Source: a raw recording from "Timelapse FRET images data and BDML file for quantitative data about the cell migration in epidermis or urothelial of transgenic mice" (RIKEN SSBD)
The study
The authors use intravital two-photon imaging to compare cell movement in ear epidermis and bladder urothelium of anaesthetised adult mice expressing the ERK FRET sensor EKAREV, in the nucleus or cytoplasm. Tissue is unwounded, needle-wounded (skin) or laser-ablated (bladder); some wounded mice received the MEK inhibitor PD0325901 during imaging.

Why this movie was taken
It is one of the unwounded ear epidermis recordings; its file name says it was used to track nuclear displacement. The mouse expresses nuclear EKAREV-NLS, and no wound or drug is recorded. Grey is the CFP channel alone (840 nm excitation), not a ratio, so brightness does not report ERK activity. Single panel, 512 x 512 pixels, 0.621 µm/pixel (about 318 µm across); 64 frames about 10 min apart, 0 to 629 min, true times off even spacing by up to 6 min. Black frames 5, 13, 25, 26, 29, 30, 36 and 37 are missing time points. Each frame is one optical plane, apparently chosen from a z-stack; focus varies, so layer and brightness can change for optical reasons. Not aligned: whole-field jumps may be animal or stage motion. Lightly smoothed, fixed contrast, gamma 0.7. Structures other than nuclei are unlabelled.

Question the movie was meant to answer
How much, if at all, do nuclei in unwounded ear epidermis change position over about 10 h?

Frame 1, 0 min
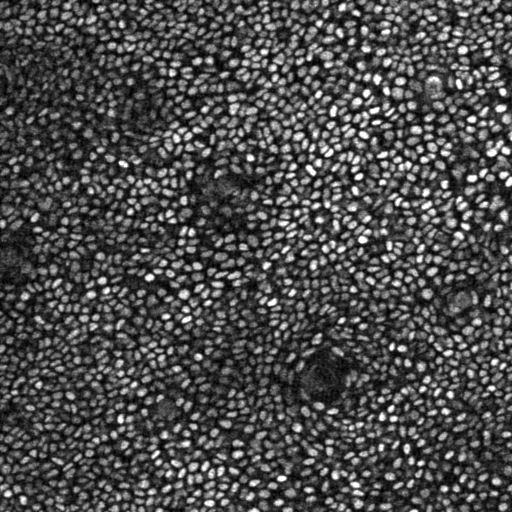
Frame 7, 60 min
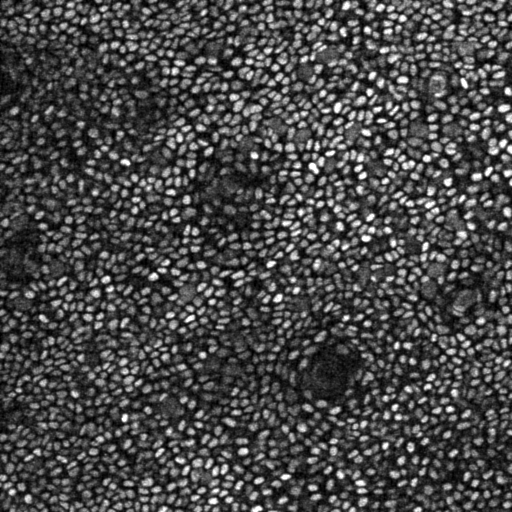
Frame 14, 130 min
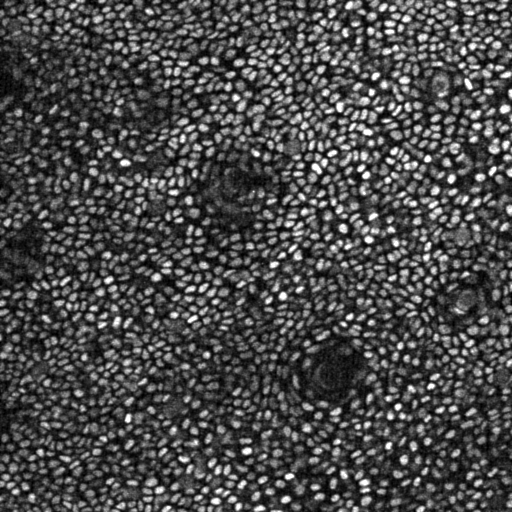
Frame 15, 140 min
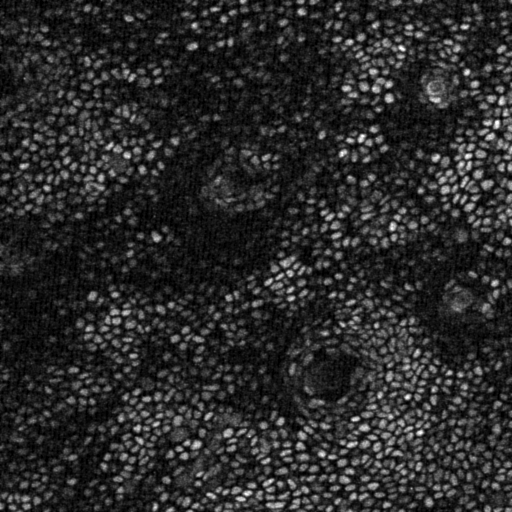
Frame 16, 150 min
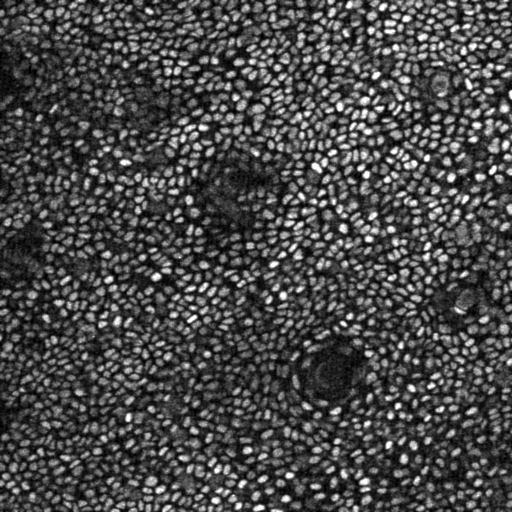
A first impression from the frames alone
Burst of near-synchronous probable mitoses at the start of the recording. Seen: almost no dim swollen bodies at 0 min, many by 50-70 min (at least twenty per the notes), few by 130 min. At 60 min the close-up shows several spaced through one region, some only about a cell or two apart. Traced bodies elsewhere resolve into nuclear pairs. Known: bursts of spreading ERK activity accompany G2/M entry in mouse ear skin. Inference: a shared trigger released a G2 cohort. Candidates are a local ERK burst, a circadian gate, or a response to anaesthesia, mounting, warming or laser light, since the burst begins as imaging begins. The background mentions no such burst, and it affects use of this tissue as a resting baseline.

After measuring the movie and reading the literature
Skin cells divide in a synchronous early wave
In one filmed mouse ear, hardly any skin cells were dividing at first, about 25 cells looked to be dividing at once within an hour, and the wave faded over the next hour or two; why it happened was not tested.

The cause of this wave is untested. One scorable movie exists here; the two others appear to carry a cytoplasmic sensor and could not be counted.

What is seen is firm. When a cell's nuclear envelope breaks down, a nuclear reporter fills the rounded cell, which looks large and dim (established knowledge). The raw count of such bodies goes from 1 at 0 min to 25 at 50 and 70 min and 7 at 130 min. With only linked events it goes from 0 to 18 and back to 5. Of 69 such events, 31 begin between 50 and 110 min. Around 37 early events the local nuclear count rises in 27 and falls in 7, against 35% rising at random sites. By eye, unblinded, about 22 of 37 clearly run from one nucleus to two, 3 do not look mitotic and the rest are unclear.

Could choosing one plane have made the wave? Probably not. Four focus measures do not track the count, and they predict 4-8 bodies throughout the rise. Future dividers are visible as interphase nuclei in the same plane. Implanted bodies are recovered at 0.95 in frame 1, though that tests only noise and contrast. Divisions outside the plane remain uncounted.

The reader placed the wave between two follicles; it covers the sheet. Events are no closer than randomly chosen nuclei, with a weak excess of pairs within about 62 um, and there is no front. A single local ERK burst is therefore unsupported; several are possible, and ERK cannot be read in this channel.

The start suggests, but does not establish, a released block. Zero linked bodies at 0 min is low against the 5.2 at 130-230 min (p = 0.006), and the excess equals about two hours of division at that rate. Against the later plateaus, however, zero is unremarkable (p = 0.15-0.22), so a spontaneous wave that happened to begin then is nearly as likely. Temperature, clock time, earlier frames and an unexposed field would be needed.

Periods of frequent division in this same tissue and mouse line are published, with ERK bursts (PMC4337632, opened). What may be new is the field-wide near-synchrony soon after imaging begins; that paper's unseen plots may already contain it. The probable source paper could not be opened. A daily rhythm may contribute to the decline, but is too slow for the rise.

For this recording, the first two hours are not a steady baseline for division. Whether that holds for other animals is unknown.

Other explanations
1. Spontaneous division period, with or without ERK bursts, about 35%. For: published in unwounded ear skin (PMC4337632), and the starting deficit is not secure. Against one local burst: published reach about 50 um, while these events span about 318 um, nearest-neighbour p = 0.68, pairs within 30 and 60 px p = 0.49 and 0.45, onset difference unrelated to distance (rho 0.01, p = 0.42). For a broad patch: a weak excess of pairs within 100 px, about 62 um (p = 0.04). Several bursts together are not excluded.
2. Light or pressure at the start triggers entry, about 10%. For: timing. Untested: no unexposed field.
3. Circadian gate as main cause, about 10%. For: M phase peaks in the early day in mouse epidermis (PMC10128966) and division declines through the movie. Against: 1 to 25 in 50 min is much steeper; clock time unknown.
4. Plane choice or contrast, about 3%. Against: focus model and implants, same nuclei seen before and after in the plane. Left open: cells dividing outside the one chosen plane are not counted.
5. Mostly non-mitotic bodies, about 2%; a minority certainly are (3 of 37 by eye).

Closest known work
PMC4337632 (Hiratsuka 2015; passages opened), the nearest. Same: unwounded ear skin, nuclear EKAREV mice, isoflurane, divisions counted, uneven in time and linked to ERK bursts. Left as new: near-synchronous onset across a whole 318 um field (31 of 69 events within about 80 min), within the first two hours of one recording. Its Figure 4A and supplement 1A plot division frequency in eleven mice and may already show such starts; plots not available.
PMC10128966 (passages opened): daily rhythm of epidermal S and M phase; slower.
PMC5033459 (passages opened): intravital epidermal division under isoflurane; about orientation.
PMC7383902 (passages opened): review, used for the probable source.
PMC5007458 (not opened, abstract): DNA damage in late G2 in culture; only a related idea.

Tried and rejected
A first max-min detector gave flat counts, contrary to the finding; its overlay missed plain bodies and marked gaps, so it was dropped. Focus as cause: rejected. Noise or bleaching: rejected within the limits of the implant test. Tight clustering and travelling front: not found. A firm deficit at 0 min: weakened by the later baselines. Removing the right-hand follicle and recurrent sites leaves the wave. Cytoplasmic-sensor movies: unscorable, not counted as negatives. Searches on anaesthesia, stress, late-G2 delay and rewarming returned no matching report.

